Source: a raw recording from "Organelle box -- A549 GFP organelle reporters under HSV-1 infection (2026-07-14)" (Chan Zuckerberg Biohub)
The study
Live A549 human lung adenocarcinoma cells, each well carrying one GFP-tagged organelle marker, are left uninfected or given mCherry-tagged herpes simplex virus 1 (HSV-1) at MOI 3 and imaged on a spinning-disk confocal. With this marker, 32 infected fields (wells C3, D3) and 18 uninfected fields (A3, B3) were filmed.

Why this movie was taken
It is one infected field of that collection, not chosen for what it shows; it may be uneventful. Top left: GFP, labelled ATG101 (autophagosome formation sites), but the name is doubtful: the pattern matches EDC4 (P-bodies) on other plates, so two lines may have been swapped. Top right: label-free phase, one plane. Bottom left: viral mCherry, which reports infected cells, one plane. Bottom right: Hoechst (DNA), one plane. Six frames at 0, 3, 6, 9, 12 and 15 h after virus was added; 0.351 µm per pixel. GFP is a maximum projection that may not span the cells' depth. Fluorescence has gamma 0.7 and fixed contrast; the brightest parts can saturate. Bleaching, drift and focus are uncorrected. Cells can move, divide or detach unseen between frames.

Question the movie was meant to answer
Do the GFP pattern, cell shape, viral mCherry and DNA stain change over 15 h after virus addition, and if so when and in which cells?

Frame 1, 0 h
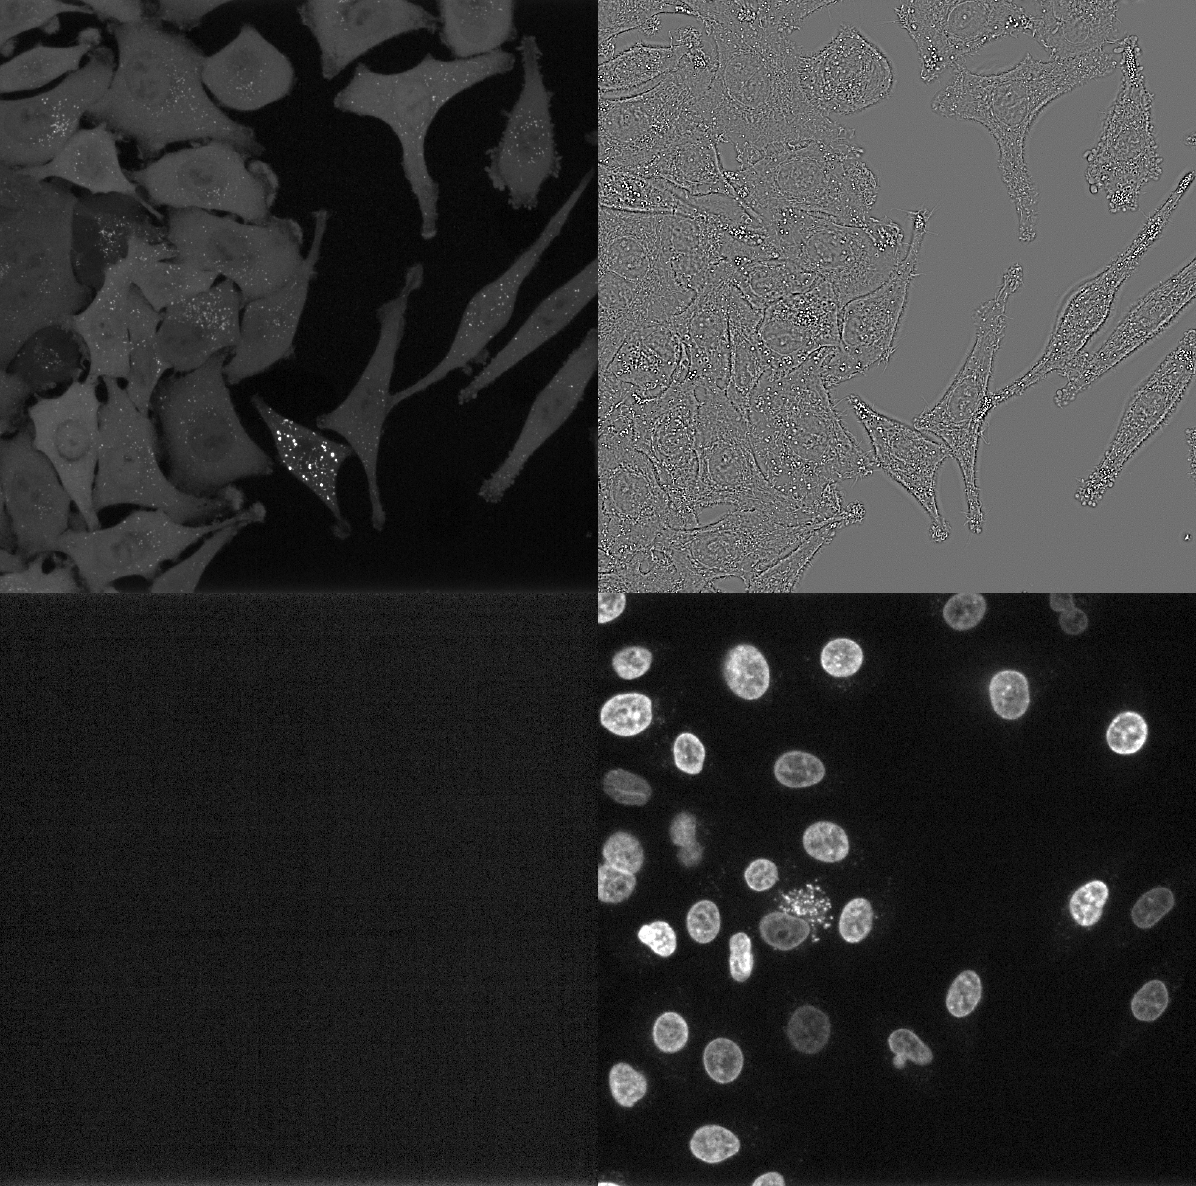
These A549 cells are an adherent lung carcinoma line about to become hosts for HSV-1. The virus enters by membrane fusion, its capsid travels along microtubules to a nuclear pore, and the DNA is transcribed and copied in the nucleus. From other work, replication compartments push host chromatin toward the nuclear edge, viral proteins curb host mRNA and autophagy, and infected cells eventually round up. At MOI 3, most cells should receive at least one infectious particle, though probably not in synchrony.

At 0 h the cells look uninfected: no viral mCherry rises above background, as expected before viral genes are expressed. Cells are spread and attached, packed into a sheet on one side and elongated with long processes where they border open space. Hoechst shows mostly smooth oval nuclei with textured chromatin and dark gaps, probably nucleoli.

The GFP protein is mostly diffuse, with small cytoplasmic puncta whose number varies between cells. These could be autophagosome initiation sites or, if lines were swapped, P-bodies, where untranslated mRNA gathers. One spindle-shaped cell already holds large, intense puncta and a nucleus with a small bleb, so this state predates infection; overexpression or stress may explain it. Another cell carries Hoechst-positive cytoplasmic granules, perhaps dye-loaded lysosomes or engulfed debris.

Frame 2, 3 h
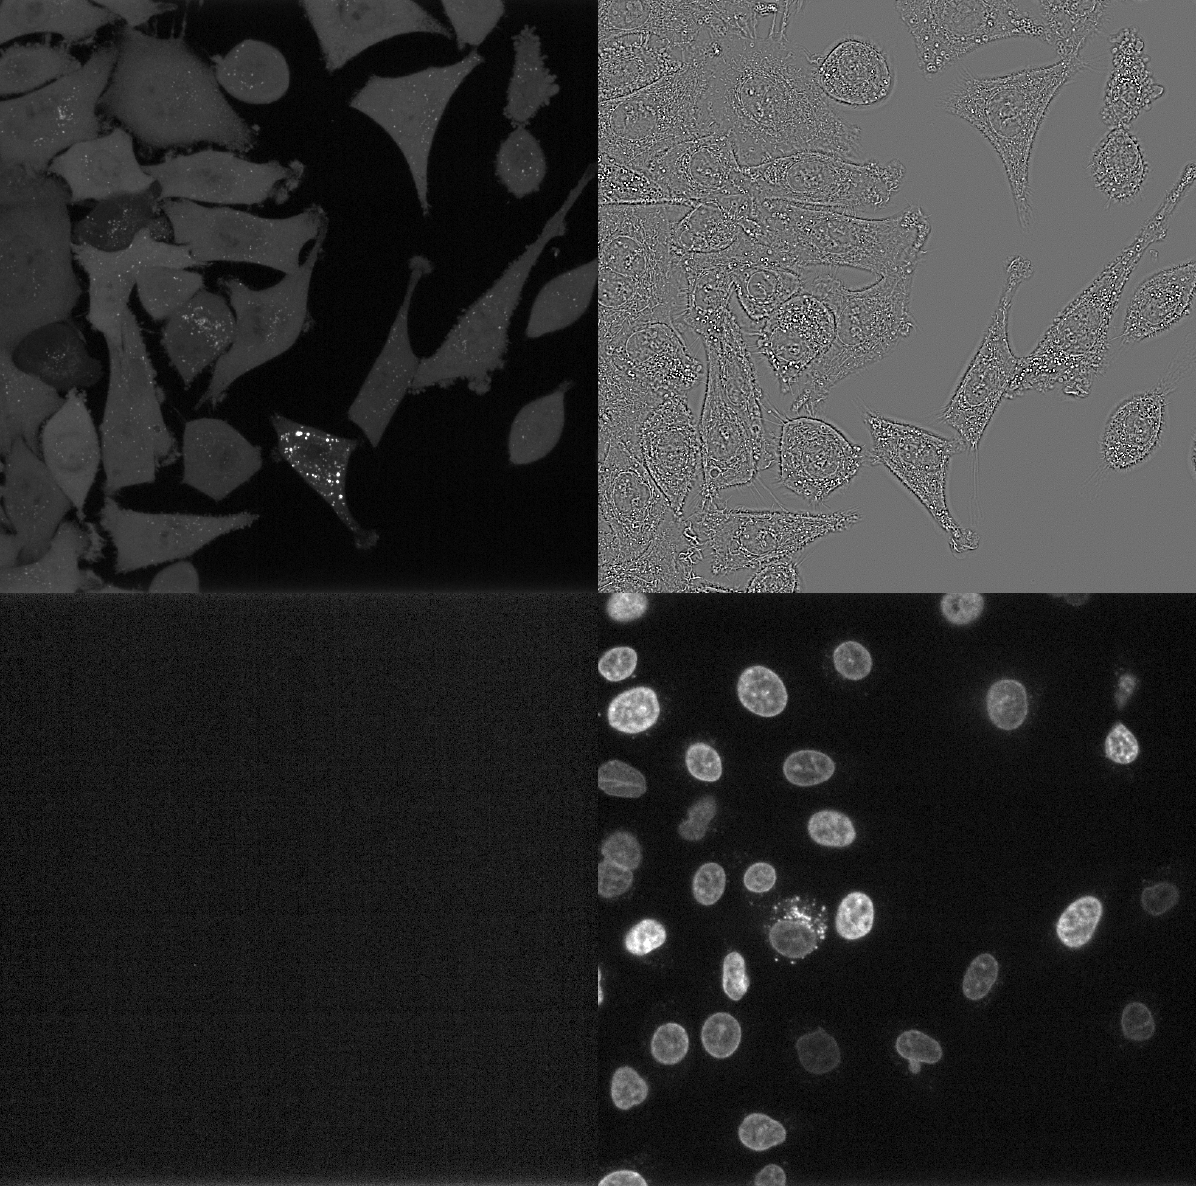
By 3 h several cells have partly let go of the substrate, while none shows viral mCherry above background. An elongated cell in the open area has shortened into a lemon shape trailing fine retraction fibres, and cells at the sheet edge have drawn in or rounded. Cells cover about 54% of the field, down from 61%, whereas uninfected cells filmed alongside spread over the same interval. This favours early HSV-1 remodelling of actin and adhesions over ordinary motility, though virus inoculum alone could contribute. One neighbour has instead broadened, with a ruffled edge.

Bright GFP puncta become fewer, but they fall at least as much in uninfected cells, so viral suppression of autophagy or of P-bodies is not needed to explain it. They persist in the granule-bearing cell and the punctum-rich spindle cell.

Most nuclei keep their oval, textured chromatin, with no clear replication compartments. Their general dimming also occurs without virus. The spiky, blebbing cell is now two lobes joined at a narrow neck, one holding the main nucleus and the other a small, irregular one; faulty division or a damaged, pinched cell could explain this.

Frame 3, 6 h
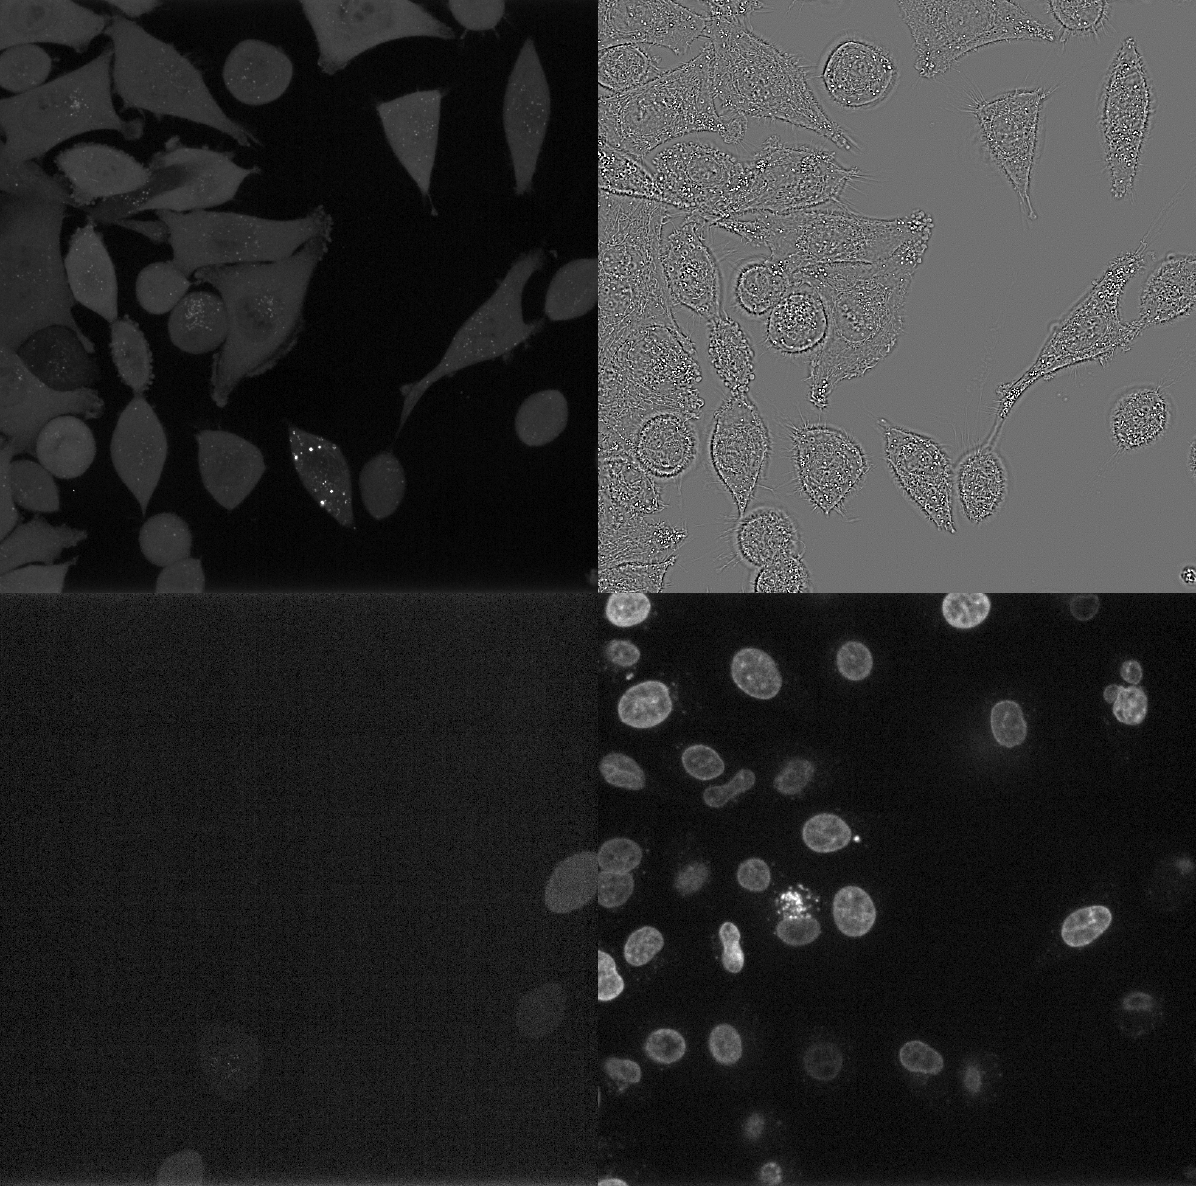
Infection now becomes visible: viral mCherry rises in four cells, meaning viral gene expression has crossed detection in the earliest hosts. All four, including the former lemon-shaped cell, its neighbour at the field edge and a rounded cell beside the sheet, were already contracted at 3 h. This strengthens the idea that viral remodelling began before the reporter appeared. The cell beside the sheet has faint mCherry speckles over its nucleus, possibly viral assemblies.

Their nuclei are faint, rim-like or crumpled. Chromatin displaced by replication compartments would fit, but rounding may lift nuclei out of the plane, and the nucleus beside the sheet was faint from the start.

Diffuse GFP is about a quarter lower than at 0 h, in mCherry-positive and negative cells alike, while uninfected cells hold theirs. Host shutoff is a probable cause: in fibroblasts the viral nuclease vhs, active soon after entry, removes about 30% of cellular mRNA per hour and lowers adhesion gene expression (PMC7925104), which could also promote rounding. Spread neighbours keep puncta; the punctum-rich spindle has fewer large ones.

Rounding also spreads to mCherry-negative cells, including the granule-bearing cell. The spiky cell is again one spindle, with a main nucleus and two small satellites, so failed division or a constricted single cell is likelier than two separate cells.

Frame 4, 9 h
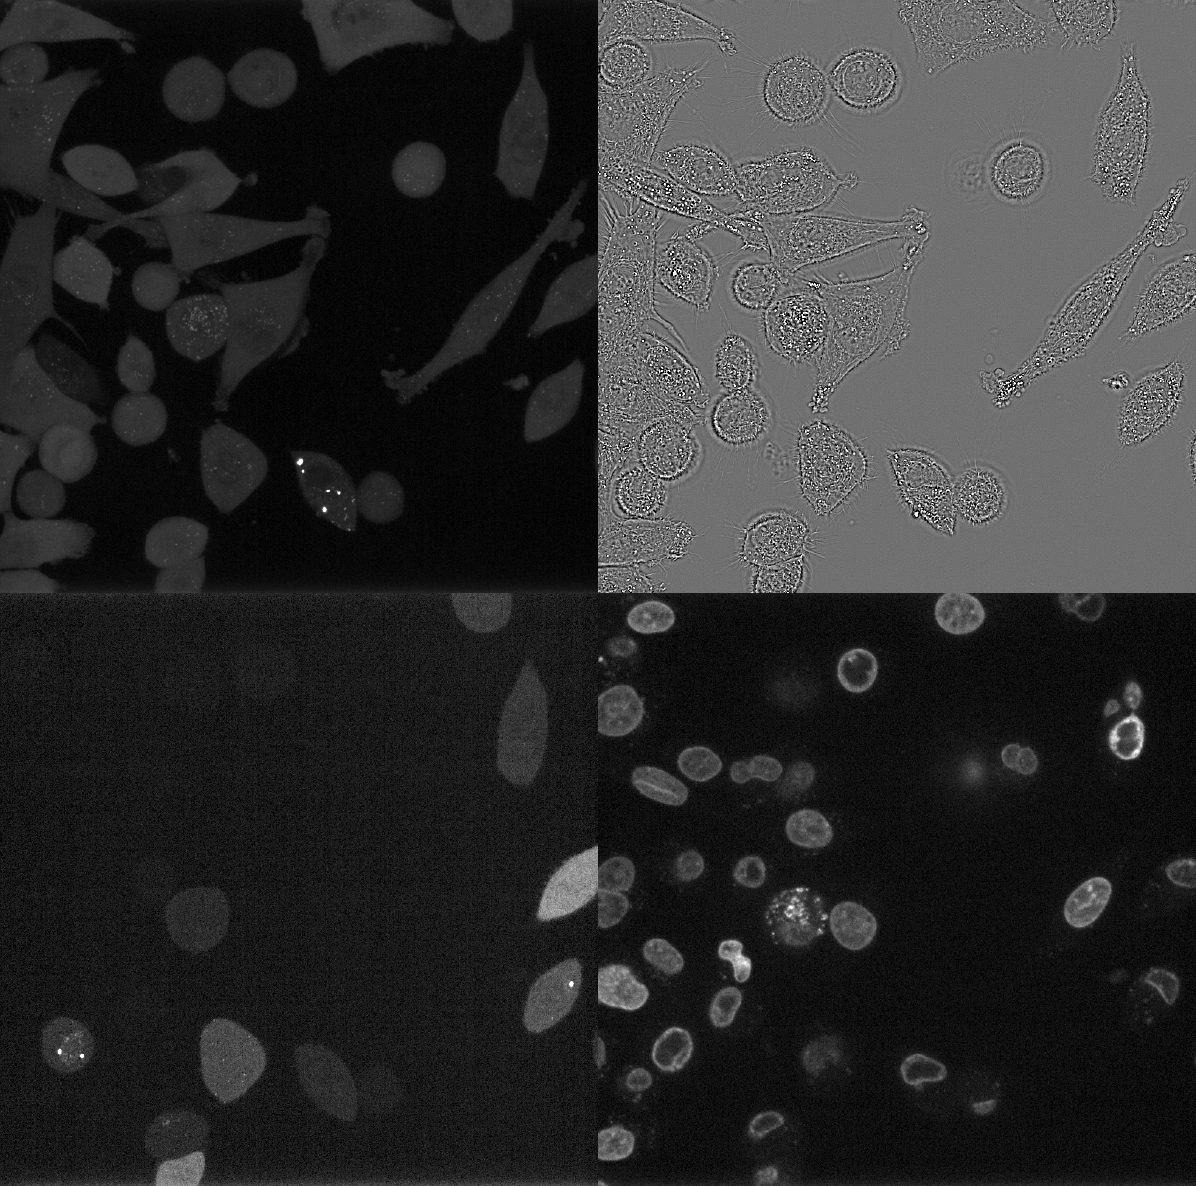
HSV-1 has now probably moved into DNA replication in many hosts. Viral mCherry is clear in about a dozen cells, up from four, and barely above background in about five more. The earliest positives, notably the one at the field edge, brighten strongly, while newer ones, including the spindle with satellite nuclei, the punctum-rich spindle and the granule-bearing cell, are dimmer. In a few hosts bright mCherry spots lie within the nuclear outline, as expected of viral assemblies or nuclear aggregates.

Several nuclei that were textured at 6 h are now sharp, hollow Hoechst rings. These in-focus rims strongly suggest replication compartments pushing chromatin outward, which rounding alone would not do. The timing fits other work, where compartments grew about tenfold in volume between 6 and 11.5 h as chromatin was displaced to the edge (PMC6832731). One rounded cell has a hollow nucleus with mCherry barely above background, so the reporter can lag behind nuclear change.

The triangular cell and a spread sheet cell become round without clear mCherry, perhaps before detection. The long spindle in open space stays negative and attached.

The granule-bearing cell keeps GFP puncta despite mCherry, and the punctum-rich cell keeps a few of its large ones, so infection does not uniformly clear them.

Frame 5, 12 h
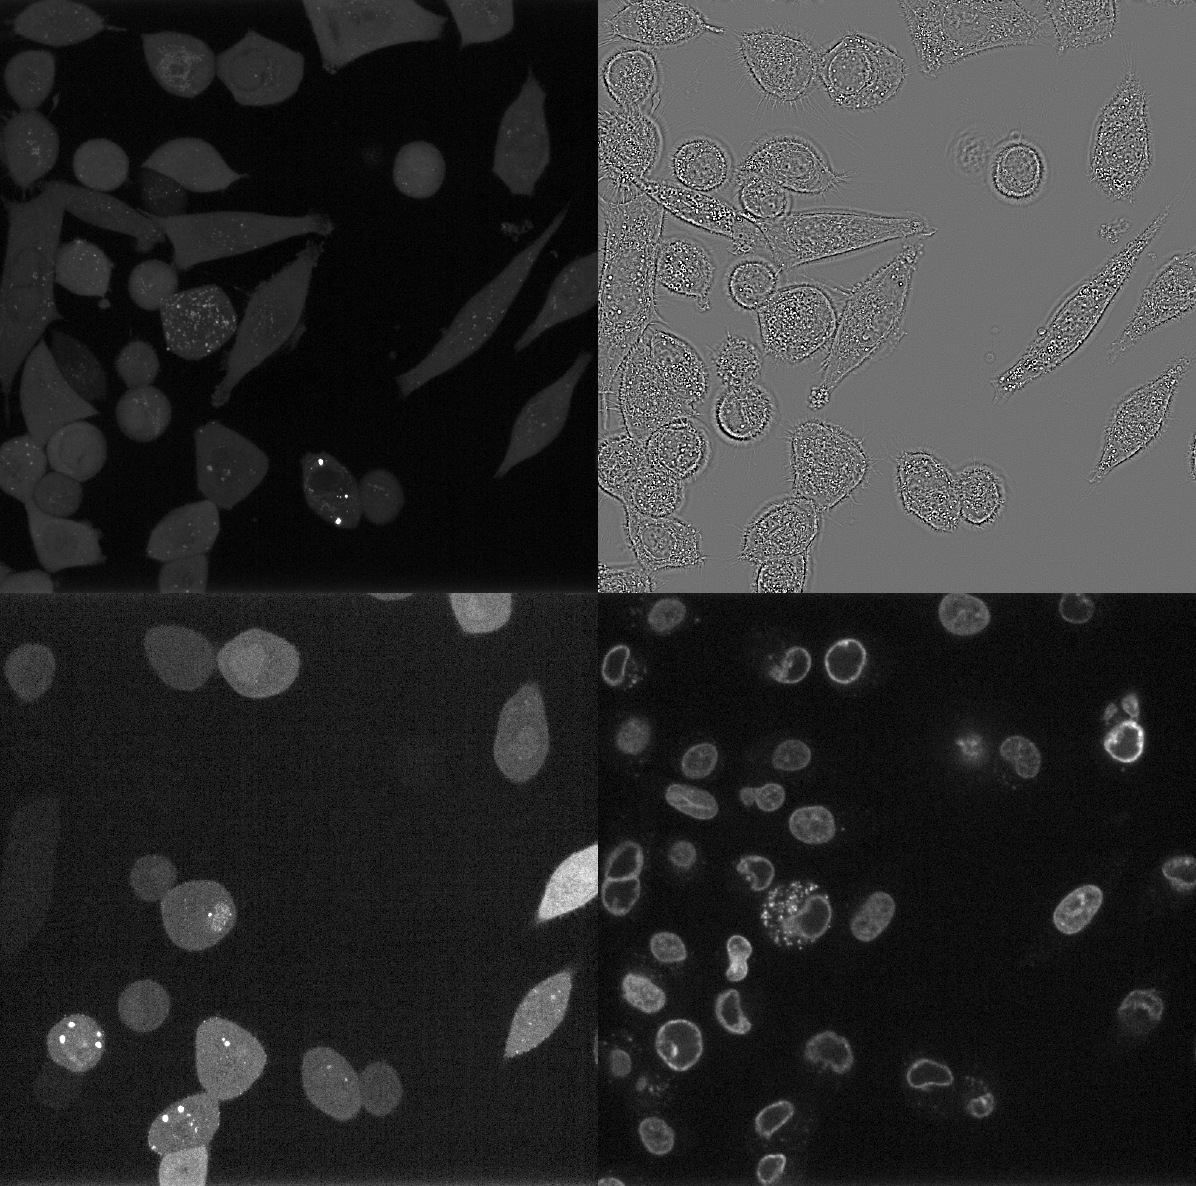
Infection is now widespread, with viral protein concentrating in nuclei. Viral mCherry is detectable in about 20 cells. The rounded pair near the sheet's outer end goes from barely detectable to clear; in the brighter one, mCherry is enriched inside its hollow Hoechst ring. In the granule-bearing cell, a speckled mCherry cluster fills the newly hollow nucleus, probably a replication compartment or capsid assembly site, depending on which viral protein carries the tag. Large spots sit within other nuclei.

Rounding is neither required nor permanent: a large spread sheet cell with two adjoining hollow nuclei is faintly positive, the rounded pair broadens, and the early positives at the field edge draw out into pointed spindles, perhaps by renewed adhesion. The lone round cell shows its first trace of mCherry, after rounding by 9 h. The long open-space spindle remains negative.

The dimmer cell of the rounded pair gathers GFP into a mesh around its hollow nucleus. If the tag is ATG101 this could be protein on stressed membranes; it could also be an aggregate, and the cause is open. Puncta are more evident in the granule-bearing cell. They also stand out in the negative spindle, though not above its 0 h number, so focus or falling diffuse GFP could explain that.

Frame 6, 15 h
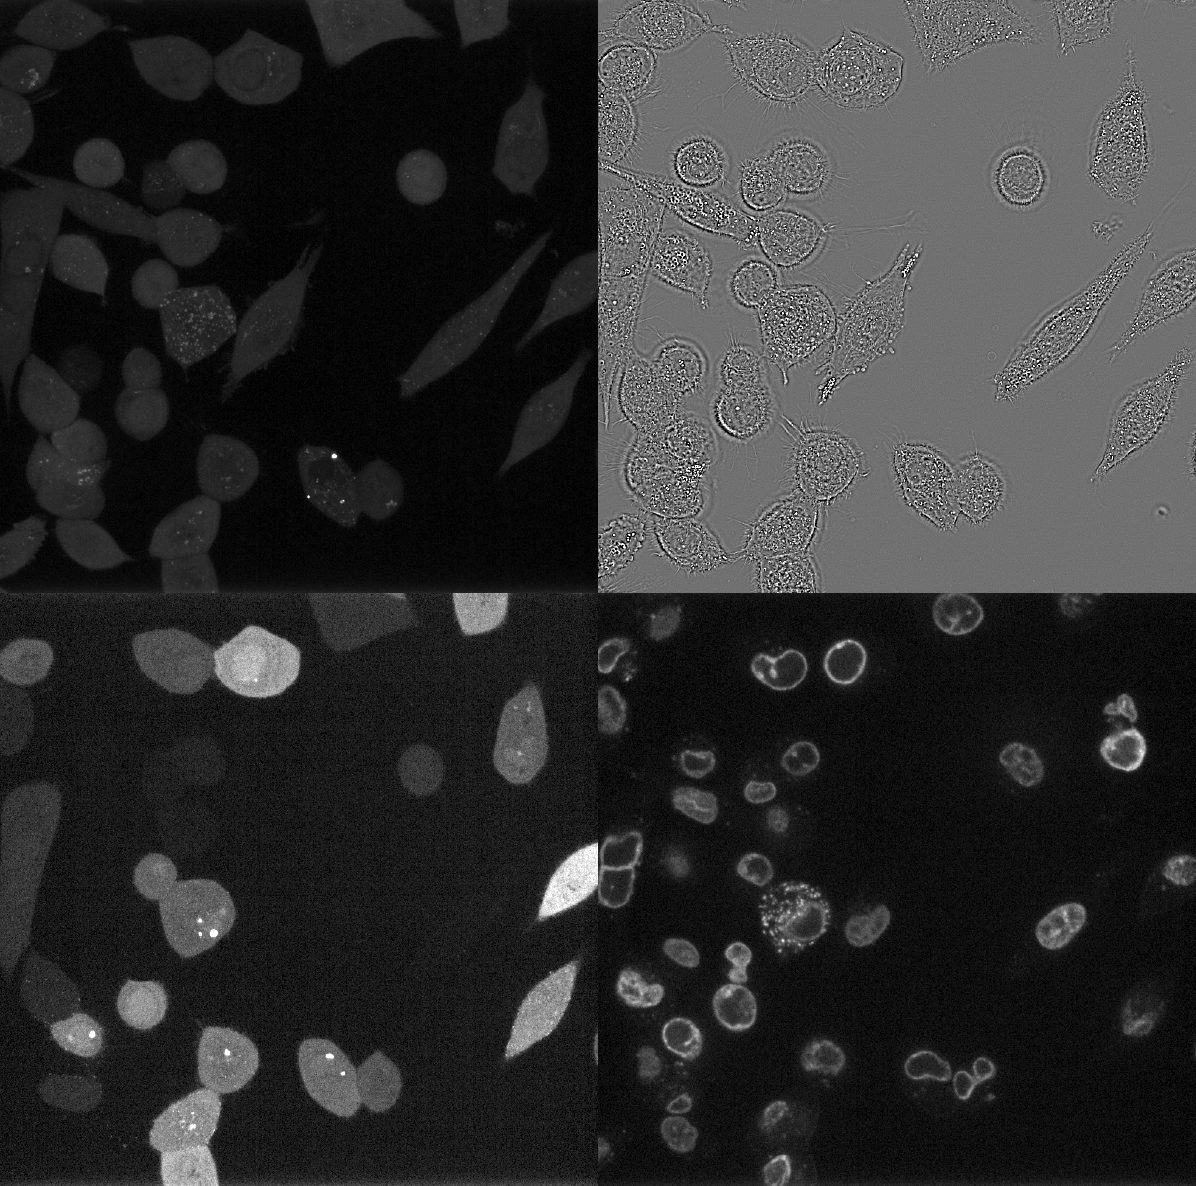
Late infection is still recruiting hosts, while viral protein reorganises inside those already infected. The lone round cell rises from a trace to clear mCherry, and the broad spread cell at the field edge becomes faintly positive as its nucleus gains a brighter chromatin rim. The round cell's change of shape therefore preceded detectable reporter, while the spread cell shows again that rounding is not required. The brighter cell of the rounded pair more than doubles its mCherry.

The tapered sheet cell abruptly withdraws its long process and rounds up, leaving thin retraction fibres, with mCherry barely above background. Viral remodelling of actin and adhesions is probable.

In the granule-bearing cell, the speckled nuclear mCherry cluster gives way to a few large, bright spots at the nucleus, probably by coalescence or redistribution of assemblies, though the single plane could miss some. Spots also intensify in the punctum-rich cell.

The long open-space spindle keeps a textured nucleus but now shows a trace of mCherry at the detection limit, so it may be a late host. The attached sheet-edge cell beside the granule-bearing one shows none.

The perinuclear GFP mesh in the rounded pair is gone, so it was brief or left view. Puncta follow no common trend, but diffuse GFP is now about 45% below its 0 h level, even in cells with little or no mCherry, whereas uninfected cells hold theirs. No host visibly lyses.

